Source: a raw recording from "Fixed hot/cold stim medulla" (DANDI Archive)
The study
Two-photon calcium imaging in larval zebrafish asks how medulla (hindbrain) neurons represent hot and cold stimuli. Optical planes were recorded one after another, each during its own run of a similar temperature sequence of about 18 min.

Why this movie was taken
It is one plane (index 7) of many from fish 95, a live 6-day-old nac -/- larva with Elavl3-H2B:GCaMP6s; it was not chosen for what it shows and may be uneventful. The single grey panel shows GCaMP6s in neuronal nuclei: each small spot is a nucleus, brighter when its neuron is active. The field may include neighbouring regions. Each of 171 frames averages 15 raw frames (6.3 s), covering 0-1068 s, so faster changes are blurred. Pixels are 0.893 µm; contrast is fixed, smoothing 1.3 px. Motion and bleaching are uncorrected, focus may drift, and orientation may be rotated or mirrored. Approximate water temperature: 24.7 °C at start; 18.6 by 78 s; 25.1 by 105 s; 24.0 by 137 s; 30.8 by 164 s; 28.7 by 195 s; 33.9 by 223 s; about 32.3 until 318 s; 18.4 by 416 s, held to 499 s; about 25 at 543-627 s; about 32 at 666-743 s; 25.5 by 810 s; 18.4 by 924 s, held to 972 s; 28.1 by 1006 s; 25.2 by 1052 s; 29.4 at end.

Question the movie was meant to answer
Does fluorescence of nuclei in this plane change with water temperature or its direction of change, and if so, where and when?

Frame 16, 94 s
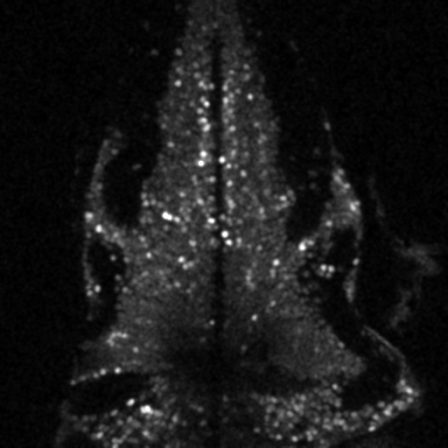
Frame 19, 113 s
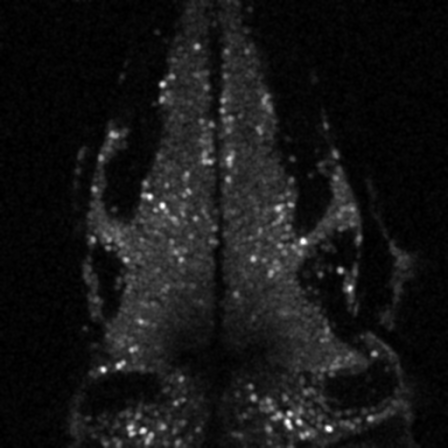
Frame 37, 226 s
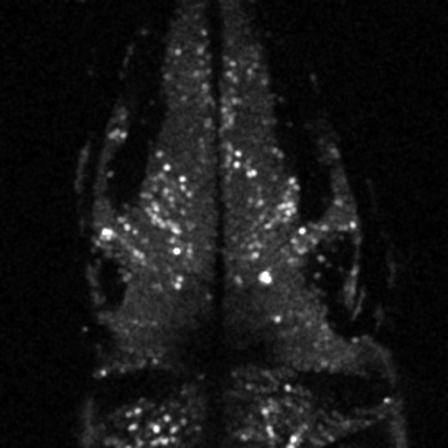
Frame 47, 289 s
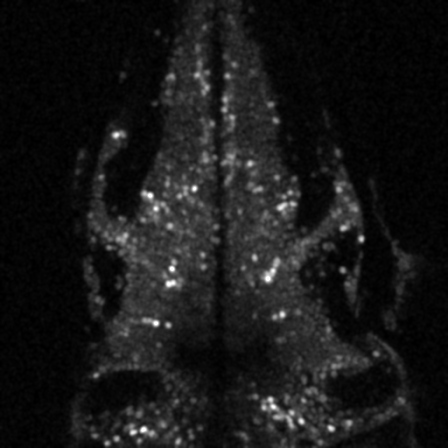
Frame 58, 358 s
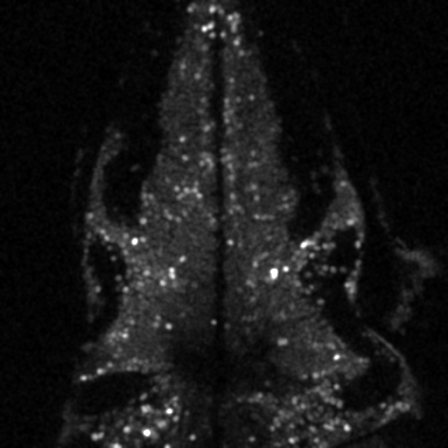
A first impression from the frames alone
One midline neuron stays on through every cold period and hands over to partners across the midline on both long rewarmings. Seen: one nucleus is bright at 75-101, 440-509 and 930-986 s, long after most medullary neurons have faded in the two cold holds. At 509-515 s it dims while two nuclei directly across the midline brighten. At 986-999 s it fades again as nuclei at the same partner positions come on. Neighbouring nuclei hold position at 509-521 s, so the first handover is not simply focus. Inference: this could be a rare sustained cold or cold-memory cell coupled to opponent cells that report cold offset. It could also be part of a left-right premotor pair, since hindbrain alternation is known to accompany turning.

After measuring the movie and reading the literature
Cold-on midline neuron real; handover not consistent
In a young zebrafish's hindbrain, one nerve cell beside the midline lit up in all three cold periods and went dark on rewarming, but it is one of several such cells, and a clear swap with cells across the midline happened on only one of three rewarmings.

Against the claim first: the swap across the midline was clear on one of three rewarmings, partial and focus-confounded on another, weak on the first, and absent at ear level in four of four other movies. Movement could not be tested, because no tail or eye record is available. What survives is the cold cell.

It lit up in three of three cold periods. The main danger is focus: single-plane recording lets tissue move through the plane as temperature changes, and the depth proxy follows temperature. I therefore compared moments with the same surrounding texture, leaving the tested nuclei out. There the cell was dark at 20.4-24.2 °C (0.02-0.13, 11 frames) and bright in matching cold frames (0.92-1.53). In the third cold period it switched on between two well-matched frames near 18.4 °C. Focus alone cannot easily produce that. These controls all come from cooling passes, and above about 25 °C the cell has left the plane, so silence there is untested. In the first long hold it was absent for a while at 18.4-18.6 °C; poor focus or a real delay could explain this. Plateaus are clipped by the display, and 6.3 s averaging hides fast order.

At 509-521 s the cell faded from 1.40 to 0.52 while three nuclei opposite rose to about 1.5, with texture held. At 993 s those three reached 0.51, 1.16 and 1.03, as texture match collapsed. On the first rewarming they reached only 0.16-0.49. They were also active without the cold cell, in cooling and at 32 °C, and one was active beside it at frame 76. Sides are mixed, though the two cells showing this are imperfect: one is graded, the other weak at the last rewarming.

The cell is not alone. After removing duplicates, 16 nuclei in this plane met sustained-cold criteria; 11 passed focus matching and 5 did not. In the other movies 6 of 9, 8 of 11, 14 of 17 and 23 of 26 testable nuclei passed, covering three fish in all. Shifted-window counts are only weak support, since other stimulus phases can give more cells.

Seen: cold-elevated nuclei at matched focus, and one genuine off/on event. Inferred: that temperature rather than movement drives them. Untested: connection, mechanism, memory. I claim no more than the nuclei counted here. The nearest paper opened, PMC10310322, describes slow heating, slow cooling and heating-rate classes in larval zebrafish; sustained cool responses are known in mouse cortex (PMC9946826). What is left is a medullary example of sustained deep-cold activity. Two relevant papers could not be opened, so even this may already be described.

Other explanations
1) Focus alone. For: depth follows temperature; the section changes in warm holds; 5 of 16 candidates fail focus matching. Against, for C: dark in 11 of 11 matched frames listed at 20.4-24.2 °C, and off/on at frames 82-84 with texture held. About 7% for C and the first clear swap; about 45% for much of the size of the 993 s event.
2) Coupled opponent cold / cold-offset pair. For: 1 clear and 1 partial timed exchange. Against: 1 weak rewarming, partners active without C, co-activity at frame 76, mixed sides, 0 of 4 movies; the 9 rewarming-type cells lie within shifted-window counts (median 4, 95% 26). About 6%.
3) Left-right premotor alternation. For: hindbrain alternation exists (PMC5608914); field-wide burst near 999 s. Against: C stays on about 80 s in one hold. Cannot be tested: no behaviour record. About 6%.
4) Cold memory or a time-in-cold signal. For: C outlasts the first minimum to 24 °C; in hold 1 it appears about 17 s after 18.4 °C. Against: lag under about 30 s, possible from indicator decay and bath-to-tissue lag. Not separable. About 6%.

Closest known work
Nearest: PMC10310322 (passages opened): larval zebrafish thermal imaging. Same: functional classes of temperature neurons, including slow heating and slow cooling clusters (enriched in forebrain) and a hindbrain heating-rate cluster. Left as new: nuclei in the medulla that stay bright through deep cold, not described in the passages read.
PMC9946826 (passages opened): mouse cortex. Same: transient and sustained cool responses. Differs: species, region, stimulus.
PMC12151342 (passages opened): zebrafish thermal behaviour, same indicator; neural responses inferred by model, no recording like this.
PMC5608914 (passages opened): hindbrain left-right alternating modules. Differs: light and saccades, not temperature.
PMC5985529 and PMC10849091 were tried but unavailable, so prior description there cannot be excluded.

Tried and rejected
Repeated or spliced frames: smallest mean frame difference 3.8 grey levels, so none. Rigid lateral drift is under 2 px. The depth proxy was too coarse alone (its PC1 has cosine -0.61 with the inter-plane axis), so texture matching was used. Planes 5 and 10 do not cover C's depth, so that cell could not be found there. Shifted-window counts for cold-sustained cells: median 1 v 18 ROIs, but up to 41 at other stimulus phases, so 18 is not extreme. Fish 88 caudal candidates are a cell active throughout warm periods and a weak mixed cell. Missing test run on review: per-cell focus matching and removal of duplicate ROIs; it cut 18 to 16, of which 11 pass. Tests that could not be run: 3D registration, behaviour, holds of varied length, ablation.

